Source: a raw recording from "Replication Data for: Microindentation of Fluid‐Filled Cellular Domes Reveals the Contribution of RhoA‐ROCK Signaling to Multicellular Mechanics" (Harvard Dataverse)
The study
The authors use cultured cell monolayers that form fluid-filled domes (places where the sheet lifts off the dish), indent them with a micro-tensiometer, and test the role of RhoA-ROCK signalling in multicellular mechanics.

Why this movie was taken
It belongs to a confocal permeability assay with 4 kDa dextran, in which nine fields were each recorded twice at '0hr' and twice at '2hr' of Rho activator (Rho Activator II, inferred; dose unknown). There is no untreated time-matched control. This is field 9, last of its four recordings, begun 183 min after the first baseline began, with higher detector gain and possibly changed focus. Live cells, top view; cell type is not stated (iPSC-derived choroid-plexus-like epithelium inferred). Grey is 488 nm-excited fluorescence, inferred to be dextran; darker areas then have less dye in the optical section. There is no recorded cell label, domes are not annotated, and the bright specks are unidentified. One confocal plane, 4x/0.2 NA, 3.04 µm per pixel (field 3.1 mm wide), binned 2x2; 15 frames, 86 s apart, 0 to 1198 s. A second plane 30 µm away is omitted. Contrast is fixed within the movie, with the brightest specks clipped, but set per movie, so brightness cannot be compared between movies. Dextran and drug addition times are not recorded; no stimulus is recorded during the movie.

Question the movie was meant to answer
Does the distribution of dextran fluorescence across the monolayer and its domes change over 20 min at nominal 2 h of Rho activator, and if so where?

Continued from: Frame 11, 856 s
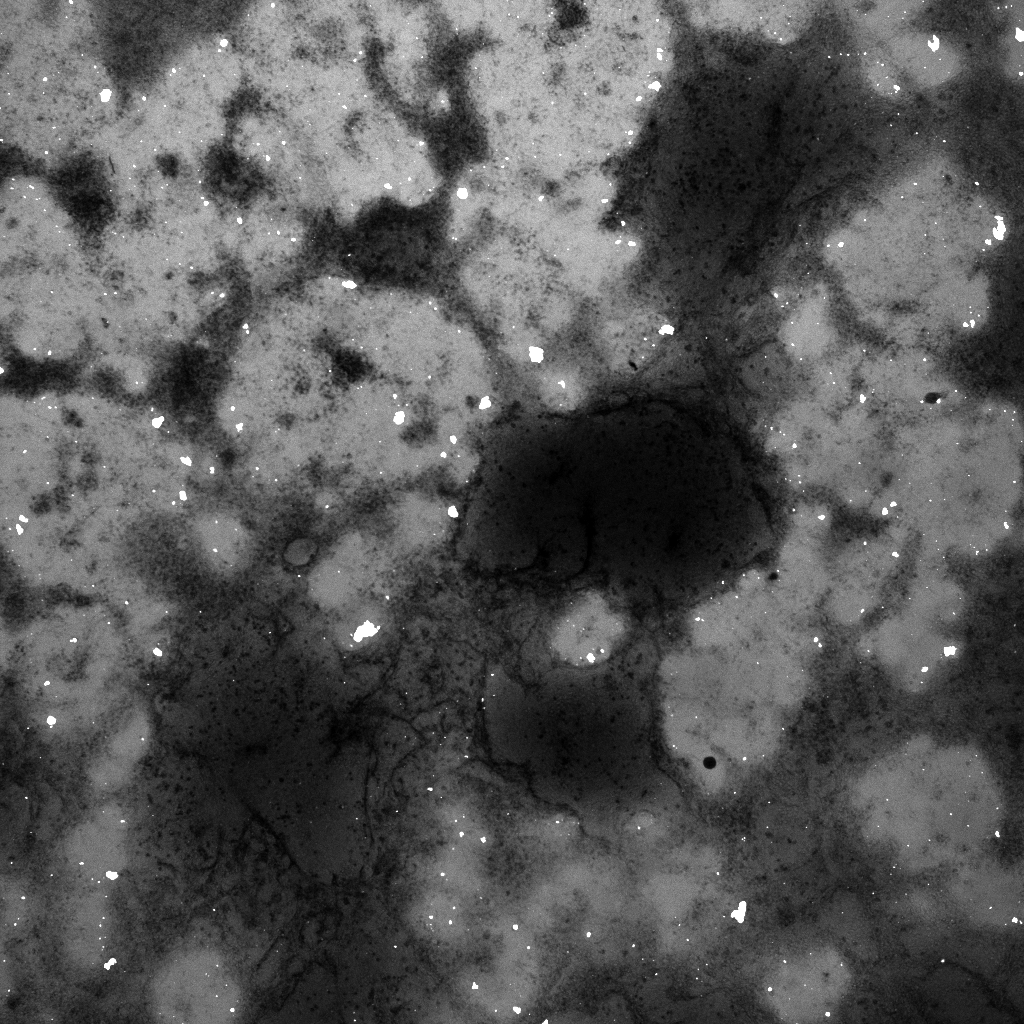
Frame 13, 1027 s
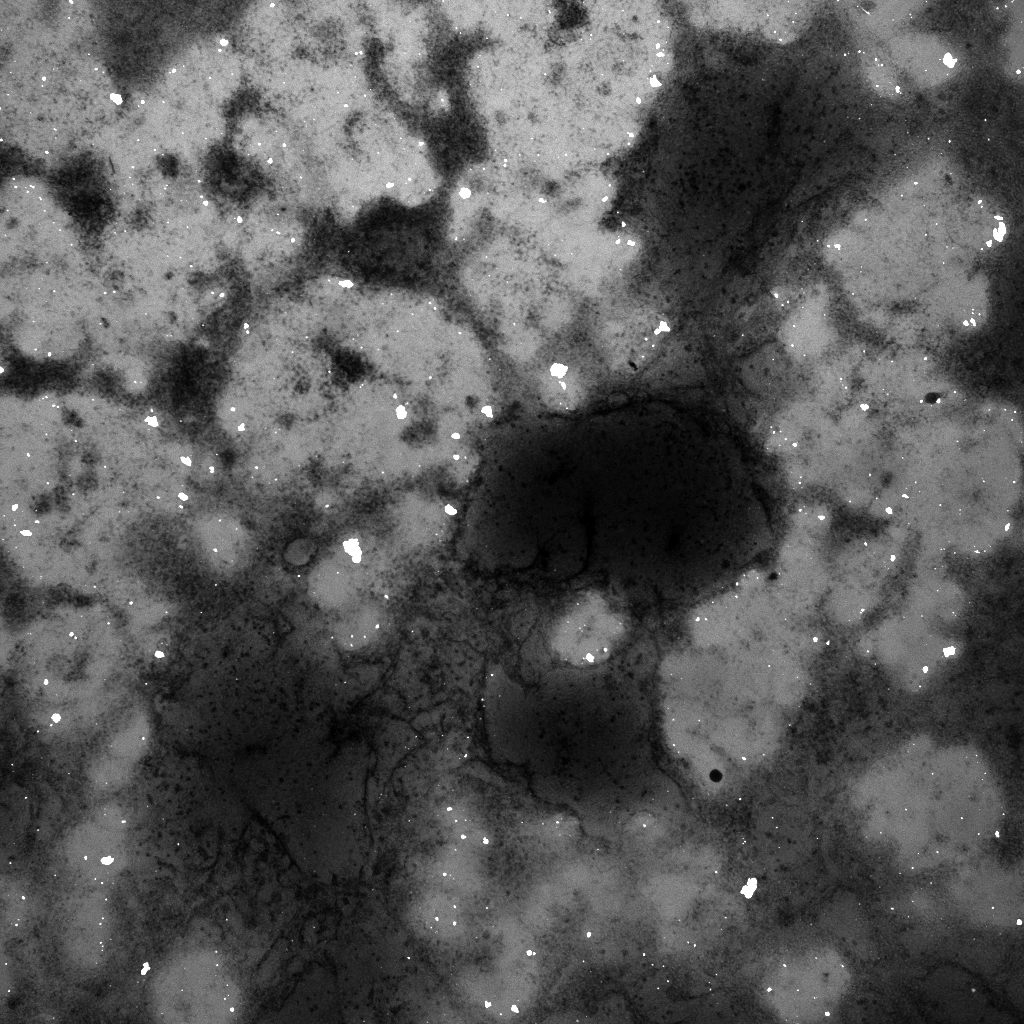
The epithelium still holds its dye borders: by 1027 s the central dye-poor region, its smaller neighbour and their fold-like margins show no contraction or collapse. Their slow brightening continues, to about 10% and 3% above the start relative to the lobes, with the broad dim area at 18%. Because these regions are so dark, this is still only about 1 to 3% of a lobe's brightness, a slow leak or slow settling of the sheet rather than filling.

Fluid is carrying the small-pool clump away after its earlier back-and-forth. The clump travels about 150 µm up into the adjoining lobe, then another 125 µm to the lobe's far end. This supports a connection wide enough for a body tens of micrometres across, so the dim band between these lobes is probably lower relief rather than a seal. That says nothing about the central region, which no large aggregate has visibly entered.

Flow elsewhere is out of step. The clump over dimmer tissue slows from its 205 µm burst to about 95, then 50 µm, turning as it goes, while the aggregate above the central region barely moves before travelling about 90 µm to a small dye-rich pocket. The round dark body returns 40 µm to its pool's end and stops. Such local timing argues against one disturbance pushing all the fluid together.

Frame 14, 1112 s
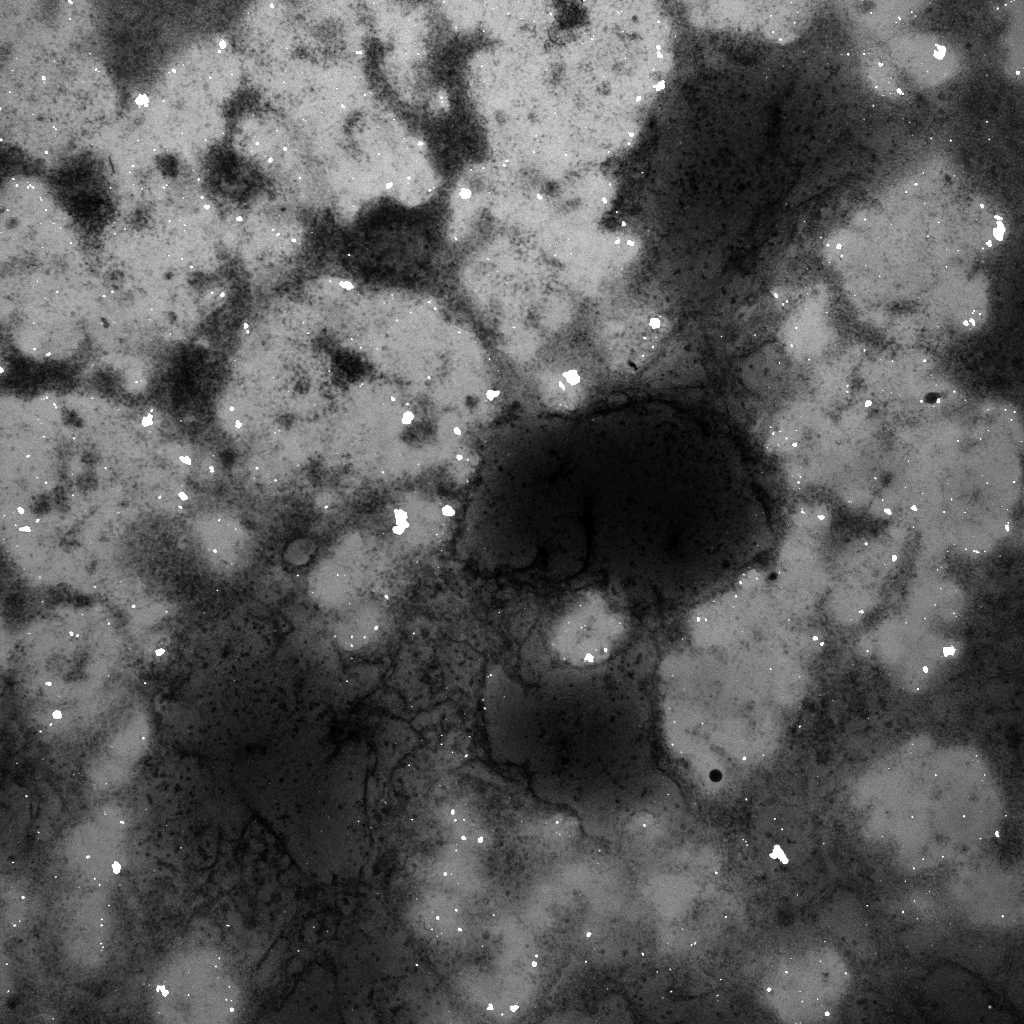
The epithelium still keeps the outlines of its dye compartments: the central dye-poor region, its smaller neighbour and their fold-like margins show no contraction or collapse by 1112 s. Dye signal inside them steps up a little more, to about 13% and 5% above the start relative to the lobes, and to about 21% in the broad dim area, so the slow rise has not levelled off.

Fluid carries the clump that left the small pool another 165 µm or so, out of the lobe, across a dim band and into the dye-rich patch beside the central region. The lobe's far end was therefore not a dead end, and this dim band, like the earlier one, is probably low relief with fluid above it rather than a seal. The clump lies short of the central region's margin, so it does not test that barrier. A smaller aggregate at the same patch's edge barely moves, probably because it is stuck to cells.

Elsewhere, the clump over dimmer tissue speeds up again, to about 135 µm after 50, while the one in the small pocket shifts only about 45 µm. The round dark body stays at its pool's end. Flow thus remains local and unsteady, its driver unknown.

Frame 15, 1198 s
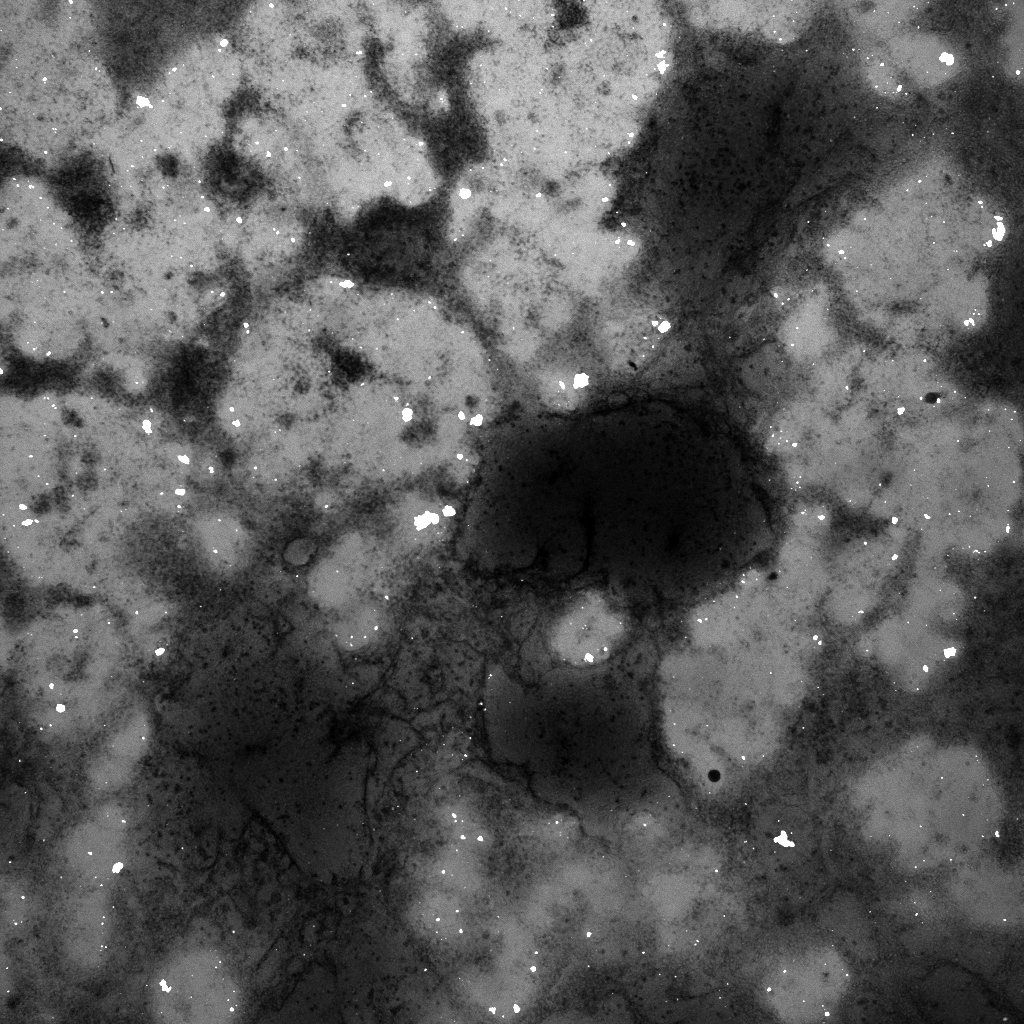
The epithelium ends the recording with its architecture intact but its dye-poor regions slightly brighter. At 1198 s the central region and its smaller neighbour keep their outlines and fold-like margins. Relative to the lobes, though, the central region's darkest part is about 13% above its start, the smaller neighbour 6% and the heart of the broad dim area 21%, while the dim tissue next to that area is 8% darker. In lobe terms the gains are only about 1 to 3%. That argues against a large new leak or dome collapse in this window and fits either slow dye entry or slow settling of the sheet. It does not show what Rho activation did to the junctions, as there is no untreated control.

Local flow carries the travelling clump about 80 µm closer to the central region. It swivels to within about 15 µm of the smaller aggregate, which still does not move and is probably stuck to cells; neither crosses the margin. In the neighbouring lobe another aggregate moves about 90 µm, while the clump over dimmer tissue slows to about 45 µm and the round dark body stays put.

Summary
An epithelial sheet, probably choroid-plexus-like, separates medium from the fluid beneath it. In dome-forming epithelia generally, ion pumping draws water under the sheet and tight junctions retain it, lifting weakly anchored patches. RhoA-ROCK signalling can tense such sheets and alter their junctions.

Here the tissue held its layout from 0 to 1198 s. The central dye-poor region, about 0.95 mm across, its smaller neighbour and their fold-like margins kept their outlines to within a few micrometres, so neither collapse nor sideways contraction was visible. These regions may be domes displacing dextran, but no height was measured. Inside them the dye signal crept upward throughout.

The fluid was not still. Loose aggregates, too large for diffusion to carry them so far, moved along different local paths. One ended roughly 0.9 mm from its start. Another mostly lingered in a small pool until 856 s, then crossed into the adjoining lobe by 1027 s and lay beside the central region by 1198 s. Some dim bands are therefore passable, probably because fluid covers lower tissue there.

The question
Dextran fluorescence does change over these 20 min, but slightly, and mainly in the dye-poor regions. Relative to the dye-rich lobes, which keep pace with each other to within about 2%, the broad dim area's heart gains about 21%, the central region's darkest part 13%, the dim area near the upper edge 11% and the smaller neighbour 6%. Two patches of dim tissue beside them lose 4 to 8%. Since the regions start so dark, the gains amount to only 1 to 3% of lobe brightness, and an unknown black level makes the percentages approximate.

A large new leak within this window is unlikely. Slow leakage fits, and so does slow settling of domes that lets more dyed medium into the optical section; the darkening neighbours favour some change of relief. Three other fields at this stage show the same rise in their darkest areas (this field and those together, 9 to 16% over 20 min). Over about the first 10 min these four gain 4 to 7%, against 1% in this field's baseline and 4% in another baseline field. Gain and sometimes focus differ between runs, and there is no untreated time-matched control, so the rise cannot be assigned to Rho activation.

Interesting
1. Dye-poor regions brighten while some tissue next to them darkens. I am confident of the pattern, not its cause. Z-stacks with a membrane label and a second, impermeant large dextran, with time-matched untreated wells, would separate leakage from changing dome height; ROCK inhibition would test the pathway.

2. Aggregates move out of step: between 685 and 856 s one covers about 70, then 205 µm, while others reverse. Several fields share one start time and frame interval, so the stage probably stepped between them and could slosh the medium; irregular convection could add to this. Cilia are less likely, since in mouse choroid plexus they move only transiently around birth [PMC4325912]. Recording one field with the stage still, and a cell-free dish, would help decide.

3. A round, dark-rimmed body about 90 µm across, lying beside the dye-rich lobes next to the central region, keeps a dye-containing interior in every frame and is already present in the baseline recording three hours earlier. It could be a small cyst, dome or fold. Its persistence is clear, its nature a guess. A z-stack with ZO-1 staining would show whether epithelium encloses it; bleaching its interior would test dye exchange.

